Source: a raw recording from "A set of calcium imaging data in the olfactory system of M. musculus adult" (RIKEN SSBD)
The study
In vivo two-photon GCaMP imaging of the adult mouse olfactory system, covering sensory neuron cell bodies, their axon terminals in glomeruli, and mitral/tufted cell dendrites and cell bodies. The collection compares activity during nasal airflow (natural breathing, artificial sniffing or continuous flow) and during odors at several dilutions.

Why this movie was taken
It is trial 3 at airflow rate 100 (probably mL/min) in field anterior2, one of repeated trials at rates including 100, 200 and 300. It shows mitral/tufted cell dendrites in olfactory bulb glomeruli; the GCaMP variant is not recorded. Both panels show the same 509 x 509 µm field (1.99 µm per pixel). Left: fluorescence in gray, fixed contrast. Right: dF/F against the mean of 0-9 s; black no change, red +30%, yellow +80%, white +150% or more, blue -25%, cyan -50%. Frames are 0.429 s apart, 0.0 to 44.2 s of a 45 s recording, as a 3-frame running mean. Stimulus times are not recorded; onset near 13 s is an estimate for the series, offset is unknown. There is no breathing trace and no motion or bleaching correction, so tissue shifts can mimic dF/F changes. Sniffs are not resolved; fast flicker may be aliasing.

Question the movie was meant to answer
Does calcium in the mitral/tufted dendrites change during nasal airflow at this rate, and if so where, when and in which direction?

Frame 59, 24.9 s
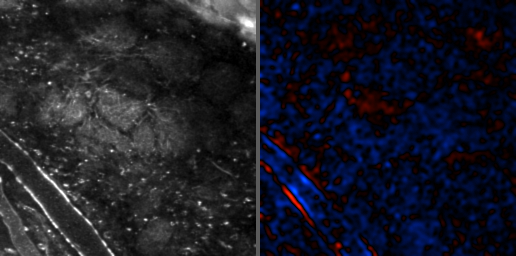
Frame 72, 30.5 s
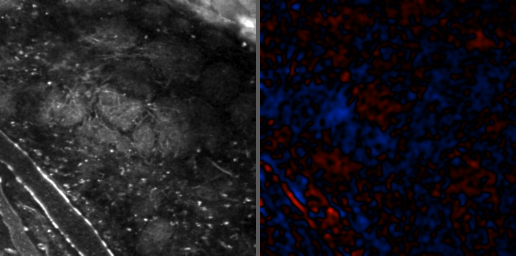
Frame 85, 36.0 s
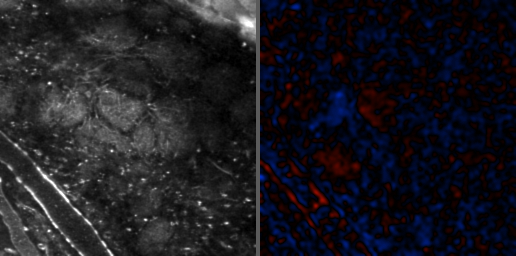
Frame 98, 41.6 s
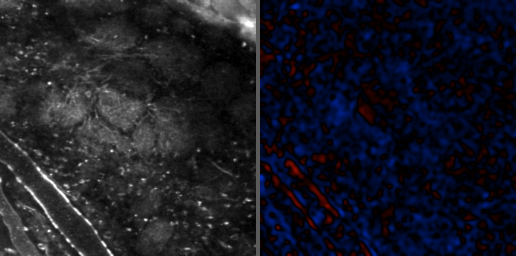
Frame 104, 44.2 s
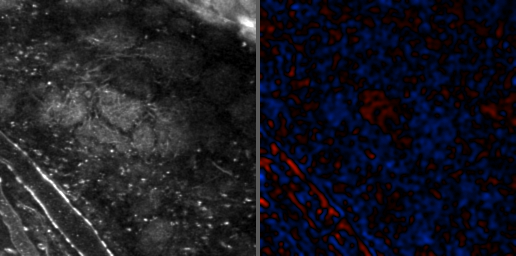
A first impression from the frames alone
The weak late map looks like an inverse of the onset map. Seen: around 32.6 s, and partly again at 40.3 s, the raised sites are those that responded least at onset: the large central glomerulus, its small neighbour, the dim glomerulus near the vessel and the far lower patch. Strongly driven tufts, especially the inner vessel-side glomerulus and the far-side lower tufts, are near or below rest. Each change is only a few percent. Inference: strongly driven output neurons may enter a long after-suppression while weakly driven ones are released from lateral inhibition, a negative afterimage of the airflow pattern. Bleaching that depends on calcium-bound indicator could give the same inversion.

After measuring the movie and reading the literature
A few glomeruli brighten after the airflow stops
Several seconds after air seems to stop flowing through a mouse's nose, two dim spots in the smell centre slowly brighten for about ten seconds, in all six recordings of one field, while many strongly driven spots sit a few percent below rest; this is a loose opposite of the first response, not a faithful negative copy.

What cannot be settled comes first. All six movies show one field, flow duration never varies, no no-flow control was opened, and receptor input was not imaged. The cause of the late pattern is therefore untested.

The pattern itself is partly there. Activity rises steeply at 13.7 s and falls at about 24 s in six of six movies. Choosing sites from this movie alone and testing the other five, three late-raised sites are raised in five of five each; the same search before onset finds none. The late-lowered sites are less secure: they shrink in the other movies, four of six stay negative throughout, and lowering of similar size appears in this movie before onset.

Across unselected blocks, with onset taken from the other movies, strongly driven places are lower late: rho averages -0.38, six of six negative, against -0.07 before onset. Without the three raised sites it is -0.25, and the surrogate test gives p=0.056. So a loose inverse exists, carried largely by a few sites.

It is not a faithful negative. Among eight driven glomeruli, undershoot does not follow onset size, nor deepen when sustained drive about doubles. An upper-right glomerulus with one of the largest onsets is still raised late in six of six. The small neighbour, weakly driven, rises little and is negative at higher flow; a weakly driven upper-left region barely changes at rate 100.

The clearest events are at the vessel-side glomerulus and the far lower patch. They climb after the apparent end of flow, peak at 29-33.5 s at 11-24%, and mostly return by 42-44 s. The rise is local and does not grow steadily with flow. The vessel-side site does respond at onset, and stays raised during flow at 200 and 300. The central glomerulus is at least partly a prolonged tail.

Vessel widening has mostly gone by the peak, and drift and focus are small. A three-frame mean cannot create a ten-second rise. Black level affects percent size. Bleaching cannot explain rises; blood absorption or baseline wander may explain part of the undershoot.

I read the rises as probable delayed OFF responses; disinhibition, rebound and late sensory input remain open. The nearest opened paper, PMC3578271, reports odor OFF responses in 2% of 91 glomerular regions and varied duration to prove it. What is left as new is a slow rise after airflow at two sites in one field. The probable source paper could not be read and may already plot it.

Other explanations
Calcium-dependent bleaching: about 5% for the whole pattern. It cannot raise a site by 10-20%, and the undershoot does not deepen as drive about doubles. It may add to slow drift: driven glomeruli are still -5.4% at 41-44 s in this movie.

Baseline wander for the negative half in this movie: 30-40%. Two pre-onset sites are -11.3% here. The across-movie mean is less easily explained this way.

Blood volume: under 5% for the rises, 20-30% for the undershoot. Vessel widening peaks near 19-20 s and is mostly over by 32 s. Capillary absorption not tested.

Motion or focus: under 5%. Structural correlation 0.967-0.976 late, 0.977-0.981 before flow.

Averaging, display or excerpting: the 3-frame mean blurs about 1.3 s and cannot make a 10 s rise; I used every frame of the gray panel, not the color map. Clipping, unknown black level and gamma can change percent size, especially in the dim far patch, but not the sign or time course; saturated pixels are 0.1%.

Shared baseline: would favour a positive correlation; onset came from other movies.

Chance spatial alignment: not excluded without the three sites (p=0.056).

Spontaneous activity: unlikely, timing repeats in 6 of 6.

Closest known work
Nearest opened: PMC3578271 (passages). Two-photon imaging of mouse juxtaglomerular neurons found OFF responses to odor offset, confirmed with three durations; 2% of 91 responding glomerular regions were OFF, 11% inhibited. Same: glomerulus-scale calcium rise after a stimulus. Different: odor instead of airflow, mainly juxtaglomerular cells; the duration test is what the present data lack. Left as new: a slow rise 5-9 s after apparent airflow offset, in mitral/tufted dendrites, at two sites in one field.

PMC6597857 (passages opened): mitral/tufted suppression linked to inhalation, including clean air; no late rise in those passages.
PMC8059884 (passages opened): prolonged glutamate increases after odor offset, resembling the central tail.
PMC13116878 (passages opened): basal glomerular map affected by nasal airflow; not post-flow dynamics.
PMC11908152, PMC5719977 (searched inside): nothing matching found.
PMC4585128, PMC8474650, PMC6367436: search result only, not opened.
PMC3767527: recalled as an odor afterimage paper, not in the open collection; a lead only.

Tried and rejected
Single-pixel correlation: weak (-0.04 to -0.37 late); replaced by blocks.

Correlation over 15 hand-placed areas, -0.53 to -0.75: given little weight, because some areas were chosen after seeing the late map. Sites picked from the main movie only were tested instead.

Sustained response as predictor: not stronger overall.

After-suppression scaling with drive: came out against.

Lowered sites as firm as raised ones: came out against.

My first wording, that the late sites were near or below rest during flow: wrong for the vessel-side site at 200 and 300; corrected.

Vessel width, registration and focus as causes of the rises: rejected.

